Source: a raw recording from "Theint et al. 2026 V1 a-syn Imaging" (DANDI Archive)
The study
Thy1-jRGECO1a mice were injected in primary visual cortex (V1) with either alpha-synuclein pre-formed fibrils, which seed aggregates in neurons, or a control solution. They were imaged awake through a cranial window over the following months, to ask how this pathology affects spontaneous and visually evoked activity.

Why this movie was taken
It is one of many recordings across mice, depths, time points and visual conditions, and was not chosen for what it shows. Mouse 342, awake and head-fixed before a black screen, 4 months after injection; upper layers of V1, 59 µm deep. The file does not say which injection it got. Two-photon imaging of jRGECO1a, a red calcium indicator that brightens in neurons and their processes when they fire; it does not report aggregates. Left: fluorescence, fixed contrast. Right: same field, dF/F against each pixel's 30th percentile in the clip, 0% black to +60% white; faint flickering grain is photon noise. Recorded at 10 Hz, 4 raw frames averaged per frame (0.4 s); 150 frames, 0 to 59.6 s, from raw frames 1552-2151 of 3000. Pixels 1.1 µm. Frames aligned sideways and smoothed; motion in depth and bleaching uncorrected; brief events are blurred. No stimulus events are listed.

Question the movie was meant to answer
What spontaneous calcium activity, if any, occurs in this field, where and when?

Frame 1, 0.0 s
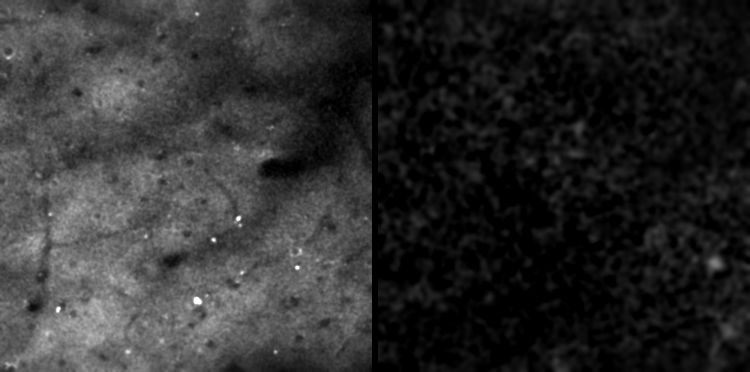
This field lies in the outermost cortex, probably layer 1, where the tissue is mostly a felt of fine processes. Thy1 typically drives expression in pyramidal neurons, so the diffuse jRGECO1a glow probably comes largely from their apical tuft dendrites and from axons too fine to resolve. Vessels contain no indicator and cross this neuropil as dark bands and branching lines; the small dark spots are probably capillaries in cross-section, unlabelled cell bodies or, in labelled cells, nuclei that exclude the indicator. The intensely bright puncta could be indicator accumulated in lysosomes, known for jRGECO1a (PMC4846379, PMC6181368), or autofluorescent material; they cannot be read as alpha-synuclein aggregates.

When these neurons spike, or their dendrites generate regenerative events, calcium enters through voltage-gated channels and jRGECO1a brightens, then dims as calcium is pumped out. In published Thy1-jRGECO1a lines the somatic signal halved in 0.11-0.18 s (PMC6181368), so a brief event may fill only one 0.4 s frame. With a black screen, any activity should be mainly internally driven, by recurrent, long-range and arousal-related input. The recording asks how such activity looks months after injection, with this animal's treatment unknown.

At this moment the neuropil is near its own baseline, with dF/F showing mostly noise. One small patch toward the field's edge is modestly raised, possibly a local dendritic or axonal calcium signal, but a single frame cannot establish that.

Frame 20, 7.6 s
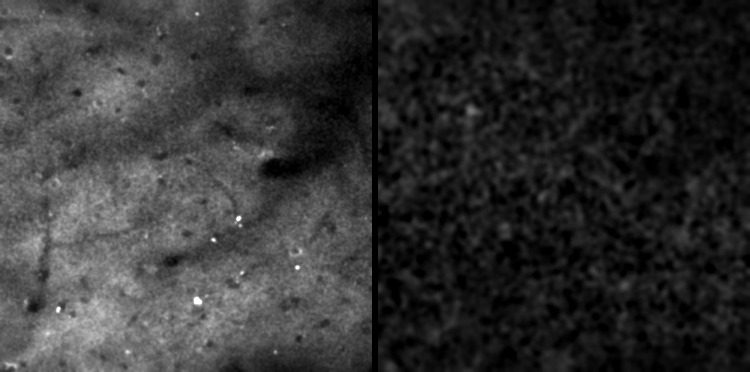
The neuropil produces its first strong calcium signals, at several separate sites within about a second, while most of the field stays near baseline. The raised patch from the first note has faded by 1.2 s, as expected if calcium was cleared. A site low in the field builds up at 2.4-2.8 s, reaches the top of the dF/F range at 3.2-3.6 s and is nearly gone by 4.4 s, so it probably fired repeatedly. A site near the top edge flares at 3.2 s and largely clears within one frame, a mid-field site rises at 3.2-3.6 s, and one beside the large vessel peaks at 3.6 s and fades through 4.4 s. The top-edge site rises again, weakly, at 6.4 s.

These signals are about 9-12 µm across even in raw fluorescence, too broad for a single bouton or spine. They more probably come from small cell bodies, or from dendritic trunks and branch points crossing the plane. Their near-coincidence could reflect shared input, but one episode could be chance. Fixed dark spots and puncta stay about as sharp, so depth movement is a weak explanation. The modest field-wide rise now, about 5%, is not enough to show population activity.

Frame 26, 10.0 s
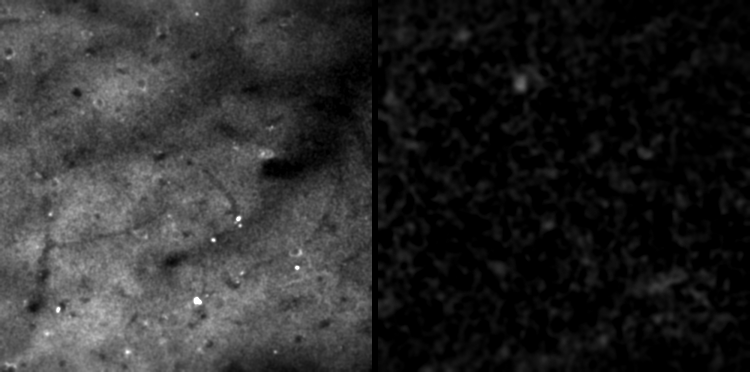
The neuropil remains sparsely active, and one site in the upper field repeats. It brightens at 8.4 s, is weaker at 8.8 s, is near baseline at 9.2 and 9.6 s, then rises again at 10.0 s. That pattern fits one structure loading with calcium, clearing it, and being driven again about 1.6 s later. A second, elongated signal about 160 µm away in mid-field peaks in the same frame, at 8.4 s, and is mostly gone by 8.8 s. Two branches of one neuron, or two neurons sharing an input, could light together like this, although a single coincidence proves neither.

At 9.2 s several separated sites rise weakly together, including the low-field site and, toward the lower right, a node with thin radiating processes, probably a dendritic branch point. By 9.6 s most have faded and the vessel-side site is raised. Vessels and fixed puncta keep their sharpness, so coincident calcium entry is more likely than a change of focus. The field-wide level is about 5% up at 8.8-9.2 s and back down by 10.0 s; this could be weak shared drive to unresolved processes, but it is too small to establish a population event.

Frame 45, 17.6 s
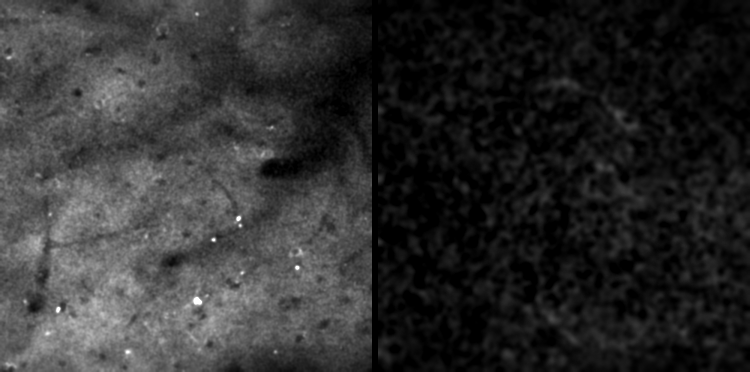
The low-field site produces another strong calcium event, comparable to the one at 3.2-3.6 s and in the same place. At 12.4 s it jumps to the top of the dF/F range, stays there at 12.8 s, is clearly dimmer at 13.2 s and is nearly gone by 14.0 s. This outlasts a single brief load in an indicator that can halve in 0.11-0.18 s (PMC6181368), so several spikes or a sustained dendritic event probably drove it. The mid-field site about 100 µm away brightens alongside it, as it did in the earlier event, which hints at shared input. A structure cut off by the field's corner flares too.

Other sites act singly. The lower-right node and its processes rise at 11.2 s, a small structure near the lower-left border flares at 11.6 and 14.4 s, and the upper-field site rises at 12.0 s. A ring-like profile in the upper left brightens weakly at 15.6 s. The tissue is otherwise quiet from 14.8 to 16.8 s. At 17.6 s faint linear signals accompany a small field-wide rise; vessel contrast does not change measurably, so they could be thin dendrites or axons taking up calcium.

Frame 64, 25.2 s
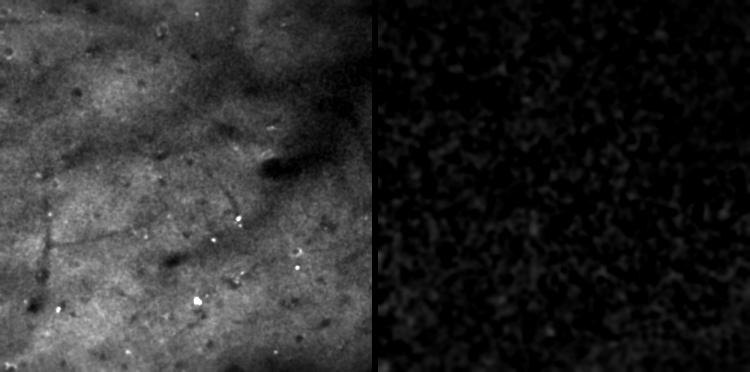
The neuropil alternates strong local calcium signals with the first clear branching dendritic event. At 18.0 s a compact site near the bottom edge and a small ring-like profile at left brighten together. The low-field site then builds from 19.6 s, peaks at 20.0 s and fades by 21.2 s, in the same place as at 12.4 s, and rises again weakly at 22.8 s. The bottom-edge site fires separately at 20.8 s, so these two neighbours, about 40 µm apart, are independently driven. A ring-like profile in the upper left also rises at 20.0 and 21.2 s.

At 23.6 s a junction low in the field lights up with two arms, one over 50 µm long, in both dF/F and raw fluorescence; by 24.0 s most of it has gone. This is probably a dendritic branch point and its daughters loaded by back-propagating spikes or a dendritic spike. Loss within 0.4 s fits the fast decay in Thy1-jRGECO1a mice (PMC6181368), and fixed vessels and dark spots do not change.

At 24.0 s a short neurite near the large vessel brightens amid a field-wide rise of about 5% that is gone by 25.2 s. Weak shared drive is possible but unproven.

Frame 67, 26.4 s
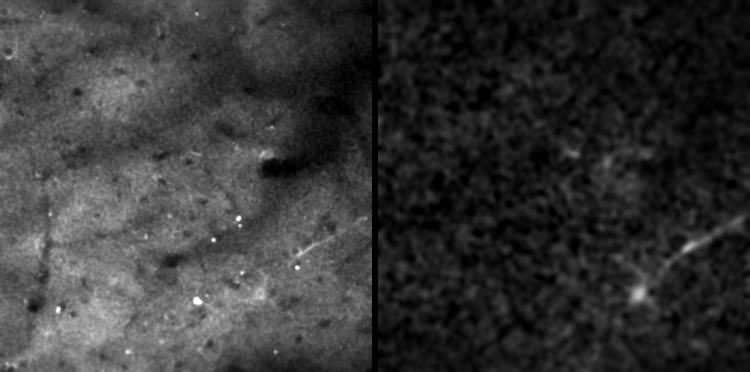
A connected, branching process takes up calcium, probably a stretch of apical dendrite with its branch point. At 25.2 and 25.6 s the neuropil is near baseline. At 26.0 s the node toward the lower right begins to rise and a long neurite becomes faintly visible; by 26.4 s the node, the neurite running over 100 µm to the field's edge and several fainter arms have all risen by about 30-45%. A spike burst or regenerative dendritic event could load such a tree within one 0.4 s frame. In awake mouse V1, calcium events in layer 5 tufts usually spread through most branches together, also in darkness (PMC6974354).

Depth movement is a weaker explanation here. The ring-like profile that the neurite passes keeps its dark centre, capillaries keep their contrast, and fixed bright puncta stay sharp in the same frames. A shift too small to blur them is not excluded. The node lies where radiating processes brightened at 9.2 and 11.2 s, so the same dendrite has probably been active before.

Short segments near the large vessel rise too, and the whole field is up by a few percent, so some weaker shared drive is possible.

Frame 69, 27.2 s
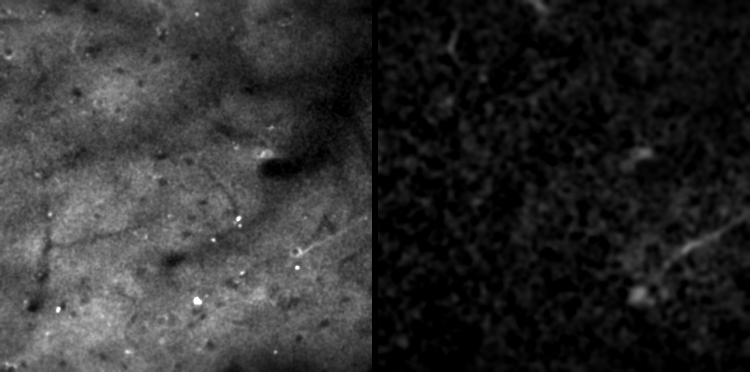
The branching process probably fires twice within a second. The neurite falls almost to baseline at 26.8 s, then returns along the same path, dimmer, at 27.2 s. A drop to about an eighth in 0.4 s agrees with calcium clearance in Thy1-jRGECO1a mice, where somatic signals halve in 0.11-0.18 s (PMC6181368); thin dendrites may clear at least as fast. A second, smaller burst of spikes or a second dendritic event would then reload it. The neighbouring ring-like profile, the capillaries and the fixed puncta do not come and go with the neurite, so movement through the imaging plane is not needed to explain the flicker.

The node behaves differently, dimming at 26.8 s to about half and partly recovering at 27.2 s. As the thicker part of the tree it has less membrane for its volume, so it probably clears calcium more slowly. Its rise and second rise in step with the neurite suggest that they are one dendrite.

Thin segments near the top also brighten at 27.2 s, and the site beside the large vessel stays raised through all three frames, which points to continued local calcium entry there.

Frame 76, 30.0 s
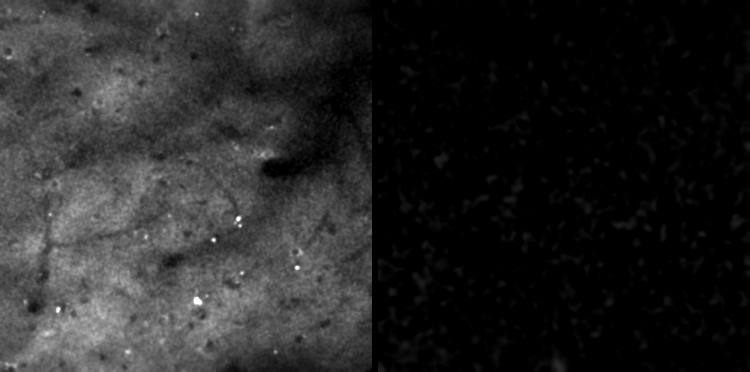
The neuropil clears the branching event, then three separate sites fire together. The long neurite is almost gone by 27.6 s; the node outlasts it and is gone by 28.0 s, as expected if calcium leaves the thicker part of a dendrite more slowly.

The vessel-side site begins to rise at 28.4 s, peaks at 28.8 s in both dF/F and raw fluorescence, falls to about a third at 29.2 s and is gone by 30.0 s. Build-up over two frames suggests repeated spikes. It is about 11 µm across and partly hollow, so a small cell body or a thick dendrite beside the vessel is more likely than a bouton.

A mid-field site and the upper-left site near the top edge rise at 28.4 s and peak at 28.8 s as well. The upper-left and vessel-side sites also fired within one frame of each other near 3.4 s, so the three may receive a common input, although two coincidences are weak evidence. The mid-field site dips at 29.2 s and returns at 29.6 s, which could be a second, smaller calcium load; fixed vessels and puncta show no matching change of focus. At 30.0 s the field is quiet.

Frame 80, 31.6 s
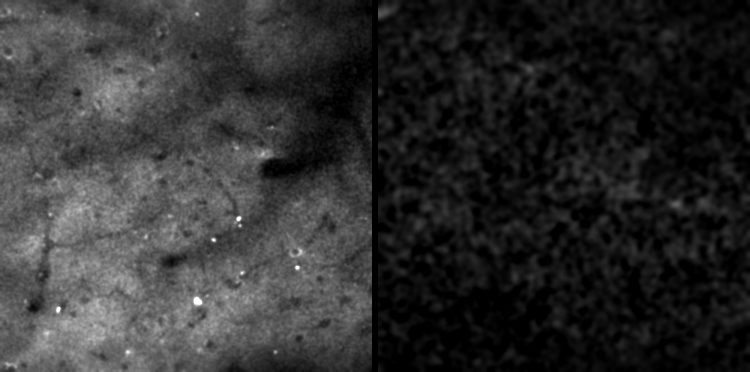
The neuropil stays near baseline through 30.4 s, then brightens gradually and diffusely from 30.8 to 31.6 s, mainly across the upper and middle field, with no strong local signal like those at 12.4 or 28.8 s. A weak, unstructured ramp of about 3% could be calcium summed over many unresolved axons and tuft dendrites as shared input, such as arousal-related drive, rises. That remains a guess, because the increase is no larger than several earlier fluctuations, and a change in illumination or in blood volume above the plane could also produce it.

Depth drift has no clear support over this second: capillaries, dark spots and fixed puncta keep the same contrast. A ring-like profile toward the lower right gives a brief, weak dF/F spot at 31.2 s, possibly a small calcium load in that structure. Faint spots in the right half of the field and at the corner at 31.6 s barely exceed the grain, so they are not convincing dendritic or axonal events. The tissue is therefore mostly idle here, without a resolvable structure clearly firing.

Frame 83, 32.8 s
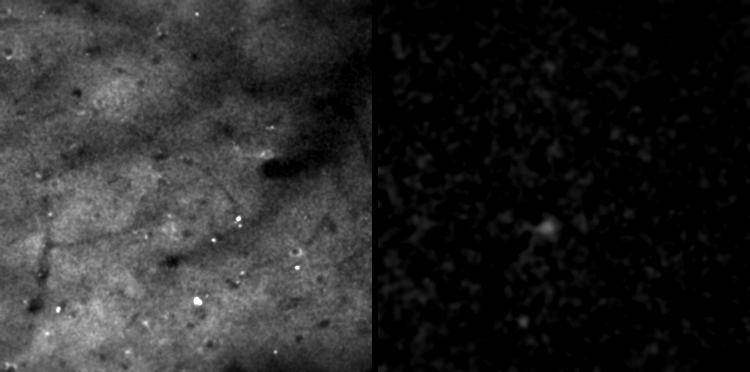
The neuropil fires again at the site beside the large vessel, one of its two most active places, then at other sites in turn. That site rises abruptly at 32.0 s in both dF/F and raw fluorescence, is much weaker at 32.4 s and near baseline by 32.8 s. Abrupt loading and loss of more than half within 0.4 s fit a short calcium load, briefer than its 28.8 s event. The vessel beside it keeps its outline, so vessel-linked motion is less likely, though not excluded.

As it fades, the low-field site that flared at 3.2, 12.4 and 20.0 s becomes weakly active at 32.4 s and persists at 32.8 s, when a mid-field node with short, faint extensions also brightens. This pair has risen together before, at 3.2-3.6 and 12.4 s. The node could be a dendritic branch point taking up calcium; the capillary running near it keeps its course and contrast, so no focus change is evident.

The diffuse rise from the last note fades smoothly by 32.8 s, without a visible shift of the plane. Weak shared input thus remains possible, but the strong signals are staggered and do not show population firing.

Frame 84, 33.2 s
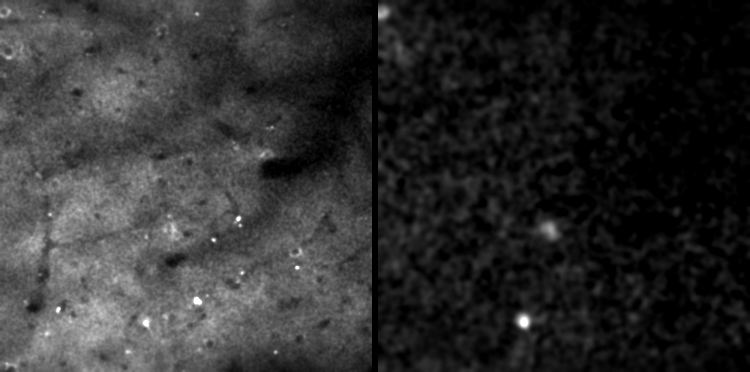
The low-field site delivers another strong calcium event, in the same place as at 12.4 and 20.0 s. It was weak at 32.4 and 32.8 s, and by 33.2 s it reaches the top of the dF/F range and stands out in raw fluorescence. A weak rise followed by a much larger one suggests a few spikes and then a burst, or a local dendritic event that grew. The signal is about 10 µm across with short tapering extensions, so it is probably a small cell body or a thick dendrite crossing the plane, too broad for one spine or bouton. Neighbouring bright puncta do not brighten with it, which favours calcium entry over a focus change.

The mid-field node strengthens in the same frame and changes shape, its brightest part extending toward the low-field site as it did at 3.6 and 12.4 s. Two neighbouring structures may therefore contribute there, one of which tends to fire with the low-field site, about 100 µm away. Shared input or branches of one neuron would explain this repeated pairing.

The structure at the field's corner is raised too, and the left side brightens diffusely by a few percent; fixed vessels stay equally sharp, so weak neuropil activity is possible, but population firing is not shown.

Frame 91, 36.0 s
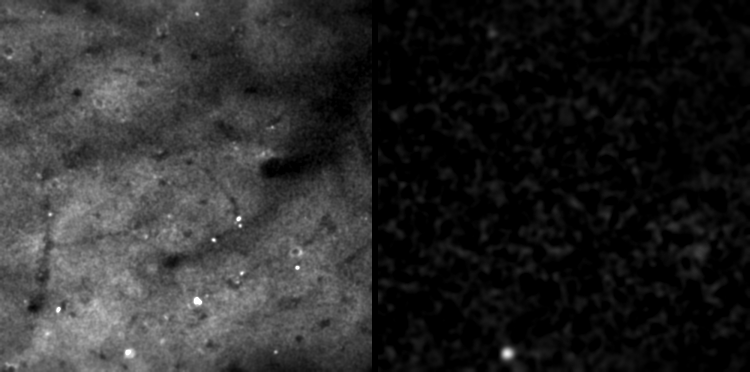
The neuropil clears its strong signal low in the field, falls quiet, then fires at a different site. The first site drops to less than half by 33.6 s, leaves only a trace at 34.0 s and is at baseline by 34.4 s. Indicator in Thy1-jRGECO1a mice can halve in 0.11-0.18 s (PMC6181368), so this slower decline at a fixed position suggests that a little calcium kept entering or was cleared slowly; the clipped peak prevents a true decay estimate. The mid-field node declines over the same frames, in step with the low-field site, which supports a shared calcium event. The corner structure fades by 34.4 s too.

At 36.0 s a compact structure near the bottom edge jumps from near baseline within one frame. It was already a bright spot in raw fluorescence and now brightens while neighbouring puncta hardly change, favouring calcium entry by a spike burst or local dendritic event over refocusing. It lies about 40 µm from the low-field site and fired on its own at 20.8 s, so the two are distinct sources. The rest of the tissue stays near baseline.

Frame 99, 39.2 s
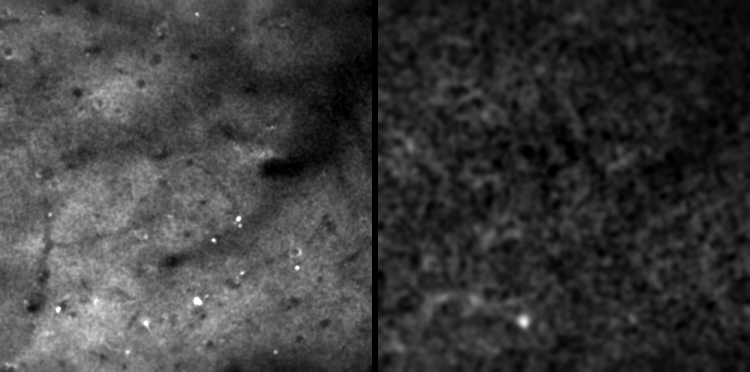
The neuropil clears its bottom-edge signal, falls quiet, then brightens across the whole field as the low-field site flares. The bottom-edge site is less than half as bright at 36.4 s and gone by 36.8 s while neighbouring puncta persist, supporting real calcium entry followed by clearance.

At 38.8 s a diffuse rise begins, with a weak signal at the low-field site. By 39.2 s that site is intense in both dF/F and raw fluorescence, a thin, arched process with brighter swellings lights up beside it over more than 100 µm, and short branches appear at several other places. The arch is probably a dendrite, or an axon with boutons; no continuous connection to the compact site is visible.

The field-wide rise, about 6-10% in every region and greatest toward the lower left, is the largest so far. Capillaries, dark spots and fixed puncta keep their contrast, so a depth shift does not explain it. Together with the scattered branches, it could be a weak population event carried by many unresolved tuft dendrites and axons. Because the vessel lumen brightens by a similar fraction, scattered light or a change in illumination may contribute, and population firing is not established.

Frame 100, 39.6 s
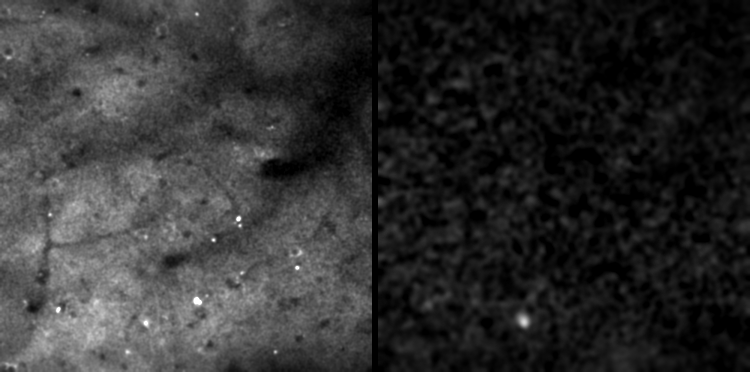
The low-field site still holds raised calcium, while the broad rise and the arched process beside it have fallen away within 0.4 s. The site has dimmed only a little in dF/F and remains a distinct spot in raw fluorescence. In an indicator that can halve in 0.11-0.18 s (PMC6181368), so small a loss means that calcium is still entering, probably with further spikes.

The arch leaves only faint fragments. Such a fast loss is within what jRGECO1a can do in these mice, so a thin process that loaded once and then cleared is the simplest reading. Capillaries on the left and in mid-field look equally sharp before and after, which gives no sign that the plane moved. The diffuse rise halves in the same frame, as a brief shared calcium load in many fine processes would, though a momentary change in illumination would look alike in the diffuse part. The compact site outlasting the arch shows that the two are driven, or clear calcium, differently; a link between them remains unproven.

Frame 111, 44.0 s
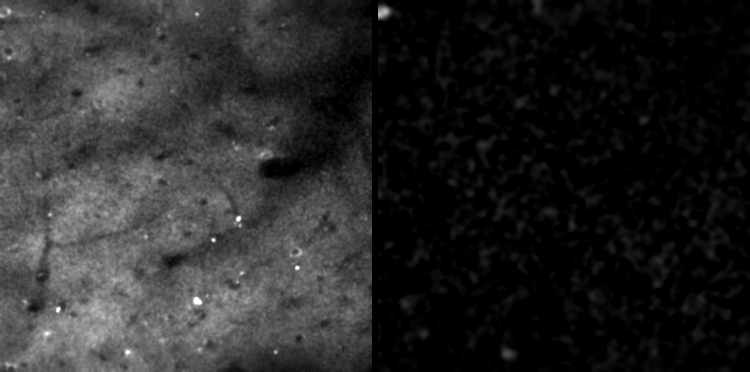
The low-field site reloads and clears, then strong calcium signals arise at scattered sites in turn. The low-field site rises again to its peak at 40.0 s, halves by 40.4 s and is near baseline by 40.8 s, so it received at least two bursts about 0.8 s apart.

At 40.8 s a compact site near the left border jumps to the top of the dF/F range and declines stepwise, still raised at 42.0 s and near baseline by 42.8 s. In the same frame a paired mid-field signal strengthens, with thin branches spreading from near it; these are largely gone by 41.2 s, as brief calcium loads in dendrites would be. At 41.2 s two ring-like profiles at left brighten as well. Fixed vessels do not change, so a few processes and small cells may be sharing a brief input.

The vessel-side site is next: weak at 41.2 s, it is intense at 41.6 s, peaks at 42.0 s, is still high at 42.4 s and is gone by 43.2 s, longer than its 32.0 s event, as repeated spikes would produce.

The corner structure flares at 43.2-43.6 s and the bottom-edge site at 43.6 s; by 44.0 s both are fading and the rest is quiet.

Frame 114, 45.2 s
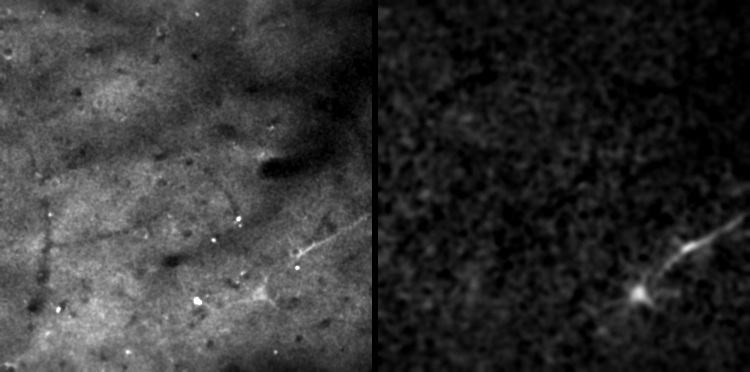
The branching process that appeared at 26.4 s lights up again, probably as a dendritic calcium event in one apical tuft. The neuropil is quiet first: the bottom-edge signal is gone by 44.4 s, the corner fades, and the lower right shows only grain at 44.8 s. At 45.2 s the node, the long neurite running to the field's edge and several short, faint arms around the node all brighten within one frame, by about 40-50%, in both dF/F and raw fluorescence. Back-propagating spikes or a regenerative dendritic event could load a branch point and its daughters this synchronously, and such tuft-wide events are the rule in layer 5 neurons of awake V1 (PMC6974354).

Depth movement is a weaker explanation. The ring-like profile beside the neurite keeps its dark centre, the capillaries keep their contrast, and fixed bright puncta are unchanged, while the same set of branches has brightened as at 26.4 s. A very small shift is not excluded. The whole field rises by about 5% at the same time, so other, unresolved processes may be weakly active too.

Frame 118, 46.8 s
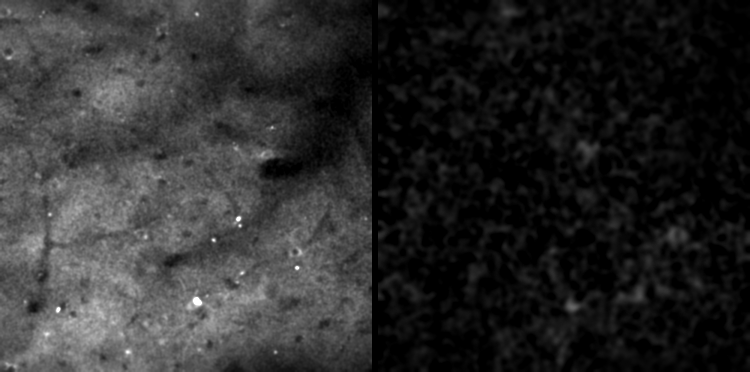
The branching process clears, fires a second time, and clears again, strengthening the case for a dendritic calcium event. The long neurite falls to about a quarter by 45.6 s and lower by 46.0 s, a rate compatible with the 0.11-0.18 s half-decay reported in Thy1-jRGECO1a mice (PMC6181368). The node dims more slowly, to under half by 46.0 s, as a thicker dendrite would. At 46.4 s both rise again along the same paths and by 46.8 s the neurite is nearly dark. The same doublet, fast in the neurite and slower in the node, occurred at 26.4 and 27.2 s. The neighbouring ring-like profile and the capillaries stay the same throughout, so passage through the imaging plane is not needed.

A site between mid-field and the large vessel rises at 46.0 s, strengthens at 46.4 s and is nearly gone by 46.8 s. Its peak coincides with the node's second rise, which could reflect shared input. At 45.6 s two weak sites brighten near the lower-left border, and the corner structure is raised through 46.4 s. The field-wide rise, largest at 45.6 s at about 6%, has gone by 46.8 s; it may be weak shared drive, but population firing remains unproven.

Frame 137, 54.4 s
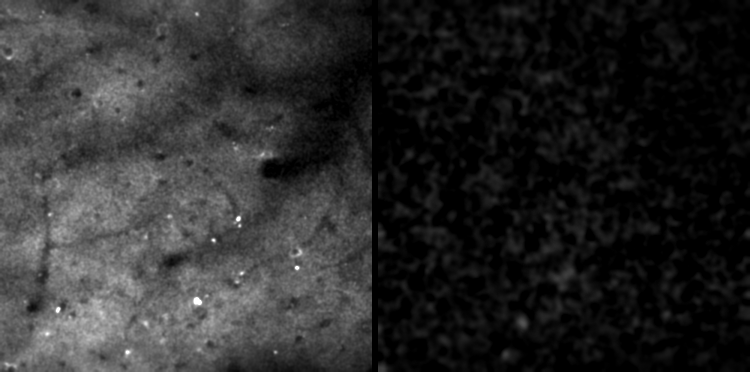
The neuropil becomes quieter, with weaker local signals at sites that have mostly fired before. A ring-like profile in the upper left rises at 47.2 s. At 47.6 s the lower-right node and its long neurite brighten again, weakly, and fade by 48.4 s: a third, smaller calcium load in the same dendrite, with its surroundings in unchanged focus. The upper-left site near the top edge is raised at 48.4-48.8 s.

The whole field dips by a few percent at 48.8-49.2 s and recovers by 50.0 s. Such a uniform change could come from illumination or blood volume above the plane, or from fewer active processes; it cannot be read as coordinated silencing.

At 51.6 s the upper-field site, the elongated mid-field site and the vessel-side site brighten together, then mostly clear by 52.0 s. The upper-field and mid-field pair also rose together at 8.4 s, so branches of one neuron or a shared input are plausible.

At 53.2-54.4 s the low-field site is weakly raised, with a fainter signal nearer the bottom edge, perhaps from few spikes. No population event appears.

